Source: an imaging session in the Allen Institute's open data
# When the scene stands still: visual cortex in a stop-and-go mouse

This mouse never settled into a run. For 26 minutes its steps drove a striped pattern across a screen, and it walked in 228 short bouts, typically 3.7 s long at 4.4 cm/s, separated by pauses of about 1.5 s. The experiment was built to ask what visual cortex does when the scene freezes unexpectedly. The mouse supplied the comparison itself, by freezing the scene over and over on its own.

The two kinds of stillness engaged largely different neurons. When the mouse stopped, half of the recorded cells quietened, but a deep-lying minority switched on and stayed on. The deep cells of primary visual cortex went on reporting where the standing stripes lay on the retina, to within about one degree. When the computer froze the scene in mid-stride, another group answered with a brief burst. That group resembles a detector of violated predictions, but in a few trials it also answered halts while the mouse stood still.

## The circuit and the experiment

Primary visual cortex (V1) receives the retinal image through the thalamus and passes it to higher areas, including the neighbouring lateromedial area (LM). Both also receive signals about the animal's movement. On one view, cortex uses those signals to predict visual motion, and upper-layer neurons report the error (Keller and colleagues, 2012; Jordan and Keller, 2020). On another, the apparent error comes from neurons that prefer slow motion and are amplified by locomotion (Muzzu and Saleem, 2021). Whether amplification is enough is disputed (Vasilevskaya and colleagues, 2023).

The mouse was a three-month-old male, head-fixed on a disc, with no task, in the session labelled first of its series. Its neurons, excitatory and inhibitory alike, made a fast calcium indicator confined to the cell body. Two-photon imaging followed 2,288 neurons for 72 minutes, at about 9.5 frames per second, in V1 and LM at depths of 60, 200, 325 and 405–415 µm. The two areas viewed overlapping parts of the screen. The top planes probably lie in upper layer 2, the small, crowded cells at 200 µm in layer 3 or 4, and the two deep pairs around layers 4 and 5, but layers were not verified. Activity is given as percentage change in fluorescence (ΔF/F).

While the wheel controlled the vertical grating, four kinds of 0.35 s interruption each occurred 35 times: the grating halted, vanished, or turned by 45° or 90°. Turned gratings drifted at a fixed rate, about three times the mouse's usual flow. Before and after this coupled period came a tuning test, in which gratings drifting in 14 directions were flashed regardless of what the mouse did. Later, a prerecorded flow was replayed with the same interruptions. Stimulus-specific responses began within about 0.1 s of the logged onsets, both early and late in the session.

## Deep cells switch on when the image stops

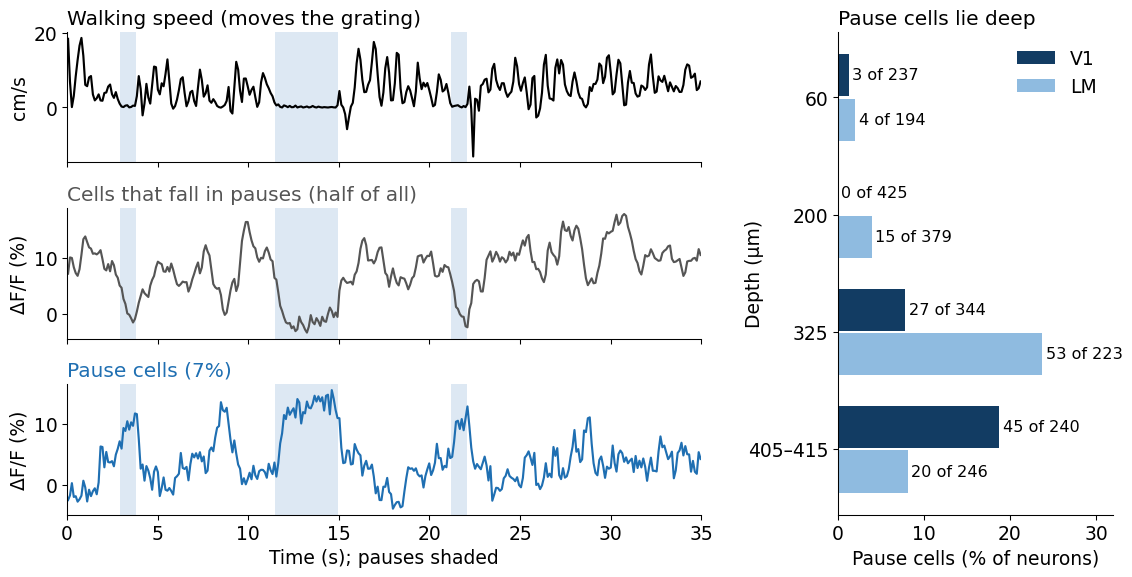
Across 103 pauses lasting at least a second, 50% of neurons reliably lost activity, about as many as when stopping had no effect on the screen. Another 167 neurons, or 7%, did the reverse, where chance would give under 1%. These "pause cells" rose by 8.8% ΔF/F, measured on pauses not used to select them, and as a group they rose in 98% of pauses. They peaked after about a second and remained active until the mouse moved again.

They lay deep. Pause cells made up 14% of neurons at 325 µm and below, and 2% above. They were most common in LM at 325 µm (24%) and in V1 at 405 µm (19%). V1 at 200 µm had none among 425 neurons, although its cells were among the most responsive in the recording. Stray light cannot explain them, because their uncorrected fluorescence rose while the surrounding tissue dimmed.

These cells follow the image more than the legs. During the first tuning test the mouse stopped 47 times while gratings kept flashing. Pause cells in V1 then fell by about 3%, and those in LM rose by only 2%, a sixth of their usual rise. Conversely, the group responded when the image stopped, whoever stopped it. In the first 0.4 s it gained 2.2% after the mouse's own abrupt stops, 1.7% after imposed halts and 2.7% after halts in the replay. The answer to imposed halts came mainly from LM (2.9%, against 0.5% in V1). Removing the moving grating altogether also worked (3%), whereas a static grating flashed briefly from a grey screen did almost nothing (0.2%).

A probable mechanism is release from inhibition. The moving grating drives many neurons, which recruit local inhibition, and when motion ends the cells with a steady input are let go. In keeping with this, 65% of pause cells were more active during a blank screen than during forward drift, against 44% of all neurons. Inhibition itself was not measured.

## Deep V1 reports the position of the standing stripes

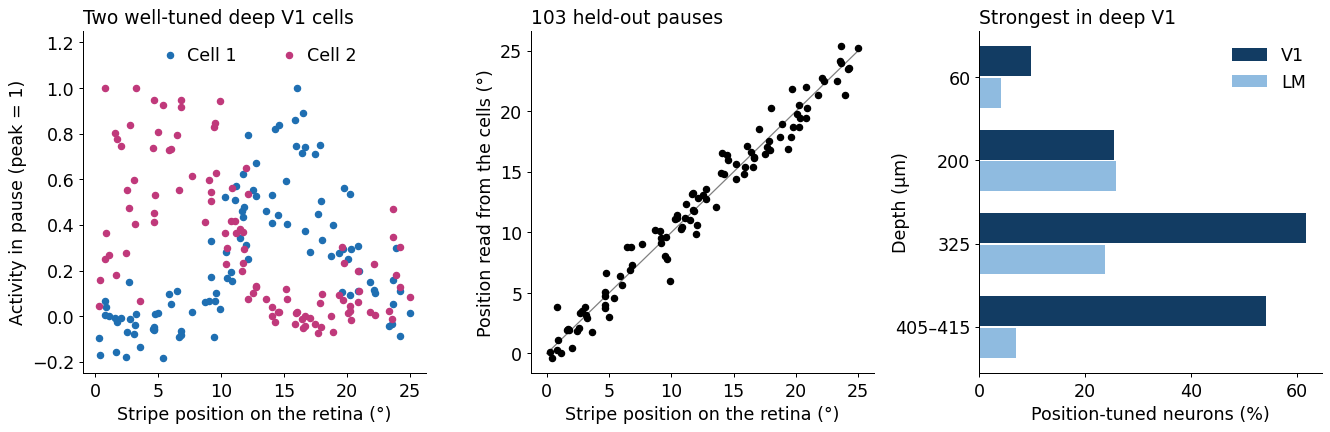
Each pause left the stripes at an arbitrary point in their 25° cycle, and many neurons cared where. One cell would be active when the stripes came to rest in one position, and another when they rested about half a cycle away. Between 0.4 and 1 s into a pause, 59% of deep V1 neurons were tuned to the stripes' position on the retina, against 1% when pauses were shuffled. The share was about 25% in V1 at 200 µm and in LM at 200 and 325 µm, and 10% or less in the top planes and the deepest LM plane. The tuning extended well beyond the pause cells, so a neuron did not need to gain activity on average to carry it.

The population revealed the stripes' position on the screen, in held-out pauses, with a median error of 1.8°, where guessing gives about 6°. Much of the remaining error came from the eye. The errors followed horizontal eye position (correlation 0.73), and a fitted allowance for gaze reduced them to 0.75°. The cells therefore report where the stripes fall on the retina. Random sets of 190 neurons from either deep V1 plane did nearly as well (0.8°). Equal sets gave 1.2–1.6° in V1 at 200 µm and the two middle LM planes, and 2.5° and 4.1° at the top of V1 and LM.

The signal faded little. In 17 longer stops, more than 4 s after the last step, the error was still only 1.1°. Calcium left over from the preceding movement cannot last that long, since responses to brief gratings died away within about a second. The image was never perfectly still, however. The stripes crept by about half a degree per second in a typical pause, and this, with tiny eye movements, may help to keep the signal alive.

Position tuning is the behaviour expected of classical simple cells, whose receptive fields have separate light and dark zones built from thalamic input. Such cells should be plentiful near the input layer, and pooling them should discard position. The pause cells fit that scheme: 47 of 72 in deep V1 were tuned to position, but only 15 of 73 in deep LM. A reasonable guess is that pause cells in V1 signal "the stripes are standing here", while those in LM signal something closer to "the stripes are standing".

## Halt cells respond most when the legs move and the image does not

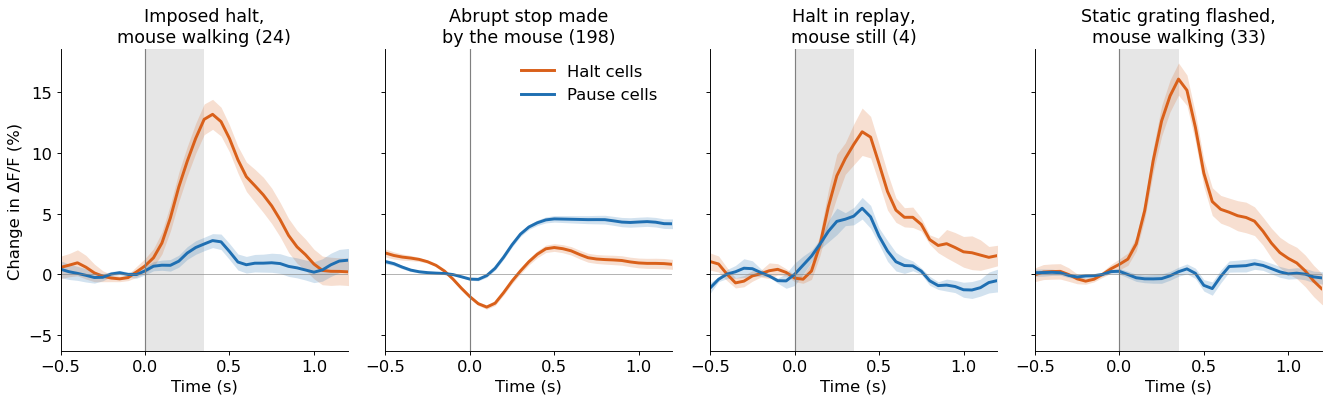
Twenty-four imposed halts caught the mouse walking. Compared with moments of similar walking, they excited 143 neurons (6%) and suppressed 116 (5%), with 1% expected by chance in each direction. The two effects cancelled, leaving mean activity unchanged (0.0 ± 0.2%). The excited "halt cells" were most common in LM at 325 µm (16%), so they were not confined to the upper layers. They made up 7.5% of V1 at 200 µm and 3–4% of the weakly responsive top planes. Only about 20 of them were also pause cells, roughly twice the chance overlap.

In several respects they behaved as error detectors should. On held-out trials an imposed halt drove them to a peak of 13% ΔF/F, and the response grew with walking speed (correlation 0.57). Little motion had to be lost: eight halts that caught the image barely moving as the mouse began a stride gave a peak of 14%. The mouse also made 198 abrupt stops of its own, many of them brief hesitations between strides, which ended faster image motion than the imposed halts did. These produced a dip and then a peak of only 2%. The ten halts that arrived while the mouse and the image were already still produced no response.

Other results point to a visual preference. In the replay, the same cells responded to all eight halts, including the four when the mouse was standing still (peak 12%). They also responded to a static grating flashed in the tuning tests, with a peak of 16% during walking and 4% during stillness. This response was fully present in the first test, before the wheel had controlled the screen at all that day. Of the halt cells, 85% preferred a static grating to one drifting forward, against 52% of all neurons.

Halt cells may therefore like a stationary pattern and be strongly amplified by walking, much as Muzzu and Saleem proposed. An imposed halt would deliver their preferred stimulus at high gain, and a voluntary stop would deliver it as the gain collapses. But a static flash during walking is itself a step without flow, which ordinary life could have taught the cortex not to expect. The case against a pure error signal thus rests mainly on four replay halts at rest, which ended motion about three times faster than this mouse's own.

## Slow walking doubles responses, and the gain moves faster than the pupil

Even this slow gait had a large effect. Among 1,465 direction-tuned neurons, the response to the preferred grating was 2.2 times larger during walking than during stillness in the first test, and 1.9 times larger in the second. Of 760 strongly driven cells, 77% were amplified in both tests and only 5% were weakened in both. The size of each cell's boost was moderately repeatable (correlation 0.34). Amplification was greater in V1 than in LM at every depth, and greater in the top planes than in the deepest.

The switch was quick. Between 0.3 and 0.7 s after the last step, tuned responses had already halved, reaching the level they would keep for the rest of the pause. Pupil diameter had by then changed by only a few percent at most. At equal pupil size, walking still raised responses about 1.8-fold.

Starting was just as sharp. In 104 starts that had no effect on the screen, 56% of neurons gained activity and 2% lost it. The population was halfway to its peak as the wheel began to turn, about 0.6 s before the pupil, a sluggish gauge of arousal, was halfway to its own.

Locomotor gain is well known (Niell and Stryker, 2010), and its circuit basis is still debated (Pakan and colleagues, 2016). The speed seen here suggests an input tied to the movement command, perhaps cholinergic, thalamic or from motor cortex. It also means that this cortex changed gain every few seconds, so an imposed halt and a voluntary stop met it in different states.

## The quiet top of the cortex answers a sudden right-angle turn

Neurons at 60 µm were poor reporters of ordinary gratings. Only 30% were tuned in the first test, against 81% at 200 µm. Yet when the long-viewed vertical grating suddenly turned horizontal, 32% of them were excited, as many as at 200 µm (31%). Their mean response was 2.2% ΔF/F, four times the 0.5% evoked by the same grating in the tuning tests. The difference held when only walking trials were compared (3.1% against 0.8%). It was unevenly shared, with a twentieth of the cells supplying 60% of the total.

Only 2% of these superficial cells were suppressed. At 325 µm the same event mostly exchanged one active set for another, exciting 26% and suppressing 23%. The deepest LM plane also showed a strongly enlarged response, so the enhancement was not exclusive to the surface. The mouse seems to have noticed the turn, slowing by 1.4 cm/s over the next two seconds or so.

The superficial response did not need control of the scene, since it was just as large in the replay (2.4%, eight trials). An equally rare 45° turn gave only 0.5% while the mouse controlled the scene, but 1.8% in its eight replay trials. One guess is adaptation, with the vertical stripes tiring inputs tuned near vertical and leaving the horizontal ones rested. The response did not, however, grow with the time since the previous right-angle turn, which ranged from seconds to minutes. Active amplification of a rare orientation fits equally well.

## Orientation preferences turn together, then turn back

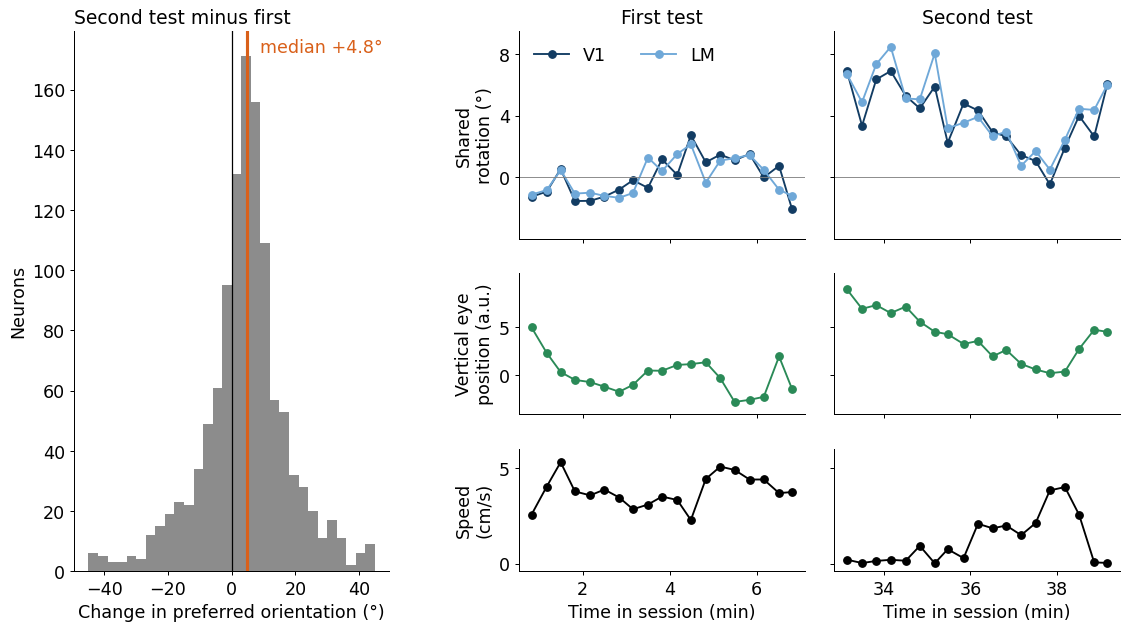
The two tuning tests began 32 minutes apart. Of the 1,226 neurons tuned in both, 85% kept their preferred orientation to within 22.5°. The median change was nevertheless 8.1°, about twice the 3.8° expected from trial-to-trial noise.

Unexpectedly, the changes had a common direction. Seventy percent of the cells turned the same way, and the median signed shift was 4.8°, where shuffled trials stayed within about 1°. The shift appeared in all eight planes, ranging from 3° to 8°. It had the same sign whatever a cell's preferred orientation. Adaptation to the vertical grating should instead have moved cells on either side of vertical in opposite directions.

The rotation was also reversible. It stood at about 6° while the mouse rested early in the second test, shrank to under 1° when the mouse resumed steady walking, and returned to about 5° when it rested again. The brief pauses of the first test produced almost none (0.5°), so it went with prolonged rest. Separate estimates from V1 and LM agreed closely across 20 s periods (correlation 0.95 overall, 0.8–0.9 within each test).

The likeliest explanation is that the eye rolled slightly about its line of sight as the animal relaxed, which would turn the image for every neuron at once. Roll was not measured, so this is a guess. The rotation did track vertical eye position in the second test (correlation 0.83) and in a later series of gratings (0.63). But the link was weak at best in the first test, and such slow signals offer few independent observations.

Removing the common rotation still left a median change of 6.6°. Individual cells may have changed as well, or been measured differently as the mouse went from walking to rest and the focus drifted, by 9–12 µm over the session. For scale, preferences followed over weeks drift by roughly 0.3° a day (Bauer and colleagues, 2024). A change of behavioural state in this mouse came with a shift many times that size within minutes.

## Shared tuning is local and shared fluctuations are widespread

Neurons whose centres lay 12–20 µm apart had slightly similar direction tuning, with a correlation of 0.10 against 0.015 for shuffled positions. The similarity fell to 0.05 at 20–30 µm and was nearly gone beyond that. Cells stacked above one another in different planes were barely alike (0.03 or less), giving little sign of columns. Because the resemblance reaches only one or two cell widths, light shared between touching cells could account for some of it.

Trial-to-trial fluctuations spread much further. Their correlation was 0.12 for cells 20–50 µm apart, 0.10 at 200–400 µm, 0.09 between depths and still 0.08 between V1 and LM. Most of this shared variation is thus common to both areas. Walking and stopping accounted for about a third of it, and some may be glow from the surrounding tissue, whose full removal halved the correlations. Halt cells showed no clear grouping within their planes, and pause cells were weakly clustered.

## What this session adds

In this one mouse, a stationary scene was actively represented. Deep V1 kept up a precise report of the retinal image, and deep cells, most clearly in LM, marked the absence of motion whatever its cause. The cells that distinguished imposed from self-made stops were a largely separate group. They combined a preference for still patterns with a strong dependence on walking, which could reflect either simple gain or a prediction of flow. Which cell types fill these roles, and whether longer experience of controlling the scene would produce a purer error signal, remain open.

